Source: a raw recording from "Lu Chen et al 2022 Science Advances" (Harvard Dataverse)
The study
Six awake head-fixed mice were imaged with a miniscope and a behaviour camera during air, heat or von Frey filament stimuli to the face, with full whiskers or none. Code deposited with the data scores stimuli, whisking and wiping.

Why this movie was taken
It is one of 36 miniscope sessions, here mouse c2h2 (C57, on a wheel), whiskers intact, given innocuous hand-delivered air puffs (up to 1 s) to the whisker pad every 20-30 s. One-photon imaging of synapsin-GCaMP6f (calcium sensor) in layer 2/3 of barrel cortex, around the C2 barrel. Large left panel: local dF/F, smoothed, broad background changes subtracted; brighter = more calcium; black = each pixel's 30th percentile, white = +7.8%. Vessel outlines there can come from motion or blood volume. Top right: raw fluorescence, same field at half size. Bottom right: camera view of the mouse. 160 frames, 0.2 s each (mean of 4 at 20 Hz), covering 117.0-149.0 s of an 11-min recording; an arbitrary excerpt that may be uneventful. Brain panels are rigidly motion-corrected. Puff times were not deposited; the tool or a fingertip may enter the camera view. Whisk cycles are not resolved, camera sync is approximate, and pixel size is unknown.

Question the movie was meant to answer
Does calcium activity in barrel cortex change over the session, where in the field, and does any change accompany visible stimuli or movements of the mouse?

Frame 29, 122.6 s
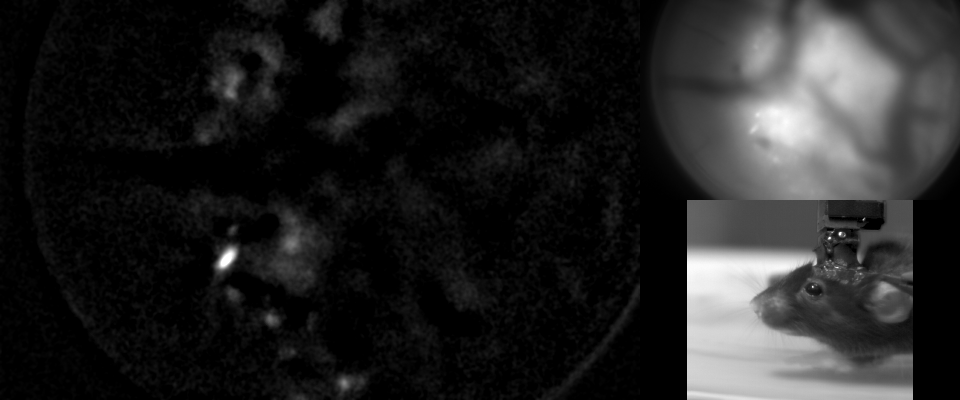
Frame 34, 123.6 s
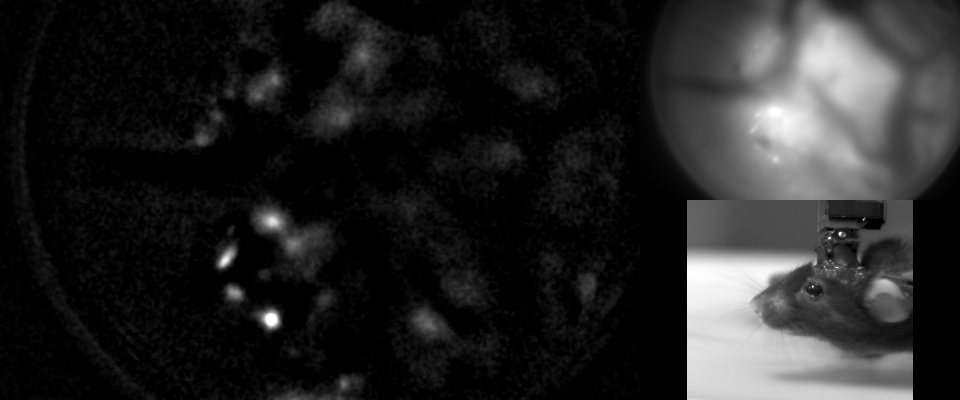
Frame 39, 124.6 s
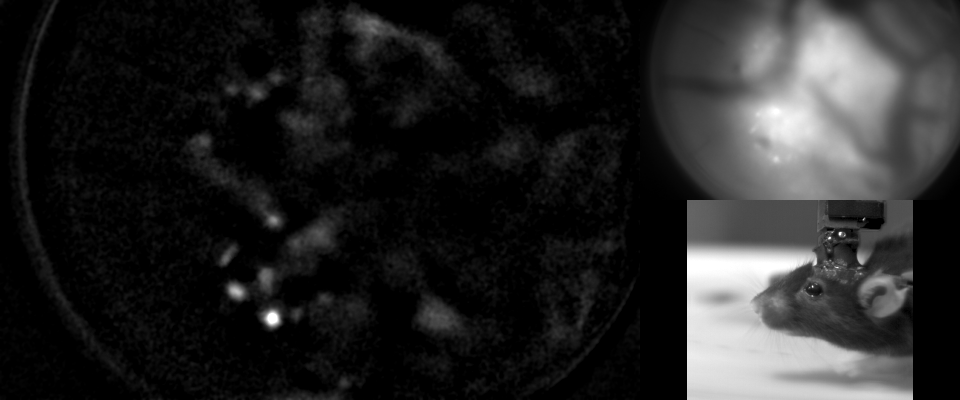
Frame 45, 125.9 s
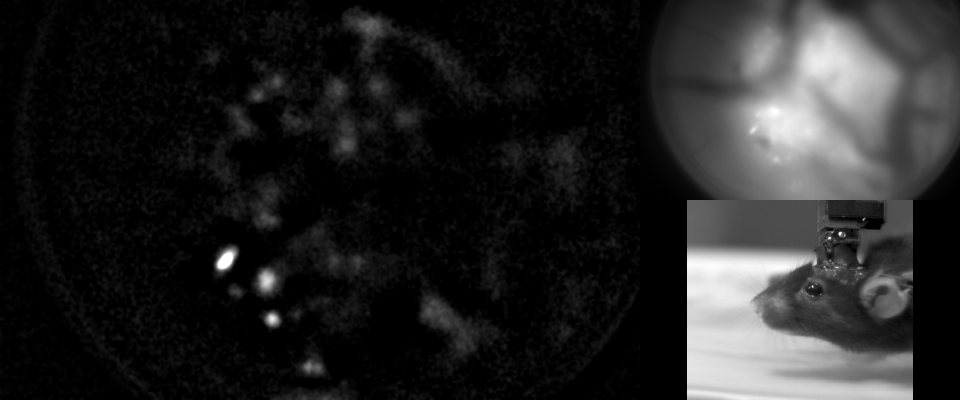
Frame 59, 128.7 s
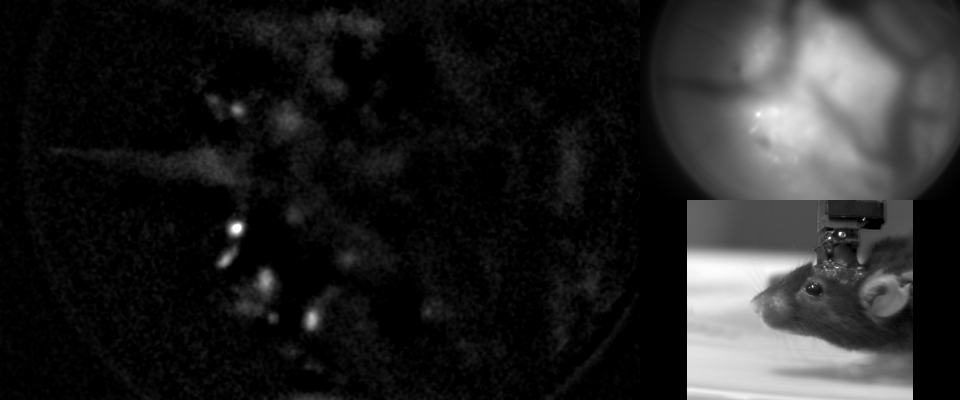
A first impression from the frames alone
A two-stage sequence, upper group then the same two lower-edge sites, may repeat after both probable puffs. Frames: after the first facial reaction (about 121.6 s) the upper group lights at 122.0-123.0 s, then two lower-edge sites are bright at 123.6-124.2 s. After the second reaction (about 141.4 s) the upper group lights at 141.8-142.6 s, then spots at nearly the same two lower positions are bright at 143.2-144.4 s. This revises my summary, which said the lower cluster responded differently: that holds for the first second, but the late part looks shared. Inference: a lag near 2 s is too long for a direct sensory volley, so the late stage could reflect arousal, renewed whisking or recurrent recruitment. Against puff specificity, the same lower sites are also lit together at 130.7-131.5 s without a tool, and at the second event one site looks like a doublet.

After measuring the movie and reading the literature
Claimed repeating two-stage puff sequence is not supported
Two nerve cells in one mouse's whisker cortex were bright about two seconds after both of two apparent air puffs, but they switched on in opposite orders, also lit together without a puff, and did not pair up after either puff in a second recording, so a real two-step response is not shown.

The claim needs exact puff times and many puffs; neither exists here. This excerpt has two contacts, so the following is a limited test.

What is seen: the same two lower-edge cells, A and B, are bright 1.6-2.8 s after 2 of 2 contacts, in raw fluorescence too. They are the only 2 of 24 lower cells to do so, slightly more than chance after correcting for choosing the best pair (P=0.048, 2 of 42 shifted positions). The upper-then-lower criterion set from these events was met at no other position of the same spacing. These results favour the first reader.

What does not hold is the two-stage sequence. At the first event B rose before A; at the second A rose before B, together with the upper cells. Unclipped raw signal shows the same reversal, so display processing did not create it. The shared picture at 2 s arises because calcium signals outlast their onsets. B was active before the first contact, the upper response was weak there, a lower cell rose as early, and one upper cell rose before the second contact. The upper rise at both contacts is not unusual (P=0.19). A and B also light together once without a tool, and upper-cell rises predict them only modestly (48% against 35%).

The same cells can be found in this mouse's trimmed-whisker session. There the late pair appears after 0 of 2 contacts. Trimming itself could explain that, so it is not a strict failed replication. A rose within about a second after 4 of 4 contacts across both sessions, suggesting an ordinary puff-, contact- or movement-responsive cell; it was the best of about forty and neither session alone is significant.

In the three other mice opened, two showed no repeating late pattern. One, c2h3, did (17 of 79 cells, P=0.001), but vessels and small displacements in that window leave its origin open.

Unreliable, cell-specific layer 2/3 responses are known (PMC1914403), as is seconds-long activity with running (PMC6565743). Nothing new is established; a delayed, whisker-dependent response of B remains possible at about 7%. The source article was not readable, so absence from it is unproven.

Cause is untested: arousal, whisking, running and recurrent recruitment cannot be told apart. I infer, at about 65%, sparse early responses mixed with ongoing activity in this one mouse.

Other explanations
1) A alone is an ordinary early puff-, contact- or movement-responsive cell, about 50% as a component of the main explanation. It was the only tested ROI to rise clearly within 1 s after 4 of 4 contacts in two sessions (53, 166, 75, 71 grey); each session alone is P=0.075 and 0.057, and it is the best of about 40. Mean rather than peak early rises in the trimmed session are small (39, 19). The event-1 bump is separated from bright neighbour (228,257) by a zero-signal gap, though background subtraction may shape that gap.
2) A real delayed B response (about 1 s), about 8%. 2 of 2 contacts with whiskers, B-only P=0.095; 0 of 2 trimmed.
3) Late recruitment by running, whisking or arousal, about 15%. B's rises correlate with lower-frame (paw-region) motion 0.6 s earlier (r=0.40, no null tested), not with ear motion at that lag; a smaller ear peak (0.27) appears at 1.4 s. Wheel speed and whisking are not resolved.
4) Recurrent or secondary-thalamic drive, under 10%; untested.
5) Motion or blood artefact for A and B, under 5%: displacement is tiny and raw local signal agrees.
Rivals 2-4 overlap.

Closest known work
Nearest opened: PMC1914403. L2/3 barrel cortex calcium imaging; mean response probability to principal-whisker deflection 0.32, neighbours differing. Same: unreliable, cell-specific responses. Differs: single-whisker stimuli, two-photon with a dye, no second-scale sequence. Left as new: nothing established; only a weak possibility that B is a delayed responder.
PMC6565743 (opened): about one third of L2/3 cells rise at running onset, for seconds. Same: multi-second L2/3 activity. Differs: quantified running and wall touch, no puff sequence.
PMC6370338 (opened): POm activation gives L2/3 depolarisation from about 0.16 s for up to about 1 s. Differs: optogenetics in rats, shorter than the claimed 2 s.
PMC8598168 (opened): sparse, neuron-specific tactile codes in awake mice; no sequence.
PMC9485231 (abstract only): few superficial cells carry much of the touch response. Differs: active localisation task.

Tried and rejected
Needed but impossible here: exact puff times, the full 11-min session (about 25-30 puffs), whisking and wheel speed. Without them a weak evoked late response cannot be excluded.

Whole-population repeat: early r=0.38, P=0.043 (hand ROIs) or r=0.34, P=0.061 (automatic); late r=0.21, P=0.17 or r=0.14, P=0.25; late r=-0.19 without A, B and their neighbour.
Other movies, late pattern: c2h6_full P=0.44, c2h1_full P=0.69, c2h2_no P=0.66; c2h3_full r=0.58, P=0.018, 17 of 79 ROIs late at both contacts against 1.9 expected (P=0.001). That field has strong vessel outlines and displacement up to 0.19 half-size px in the late window, so I do not claim it as neural, but I have not excluded it. It shows that the test can find a repeat.
Upper-to-B correlation peaked at 0.58 on a trimmed range, 0.38 at +1.2 s on the full trace, P=0.60; outside the events 0.09-0.20.
In the trimmed session A met a peak-based late criterion at 1 of 2 contacts (93 grey), but its mean late rise was only 0 and 28.
Processing: 30th-percentile clipping could fake onsets and averaging blurs lags below 0.2 s, but the A/B order also reverses in unclipped raw signal. Saturation touches B's peak, not onsets. The 32 s excerpt limits events to two, which could produce an apparent repeat. Camera sync is approximate, so contact lags are uncertain; A-versus-B order is not.

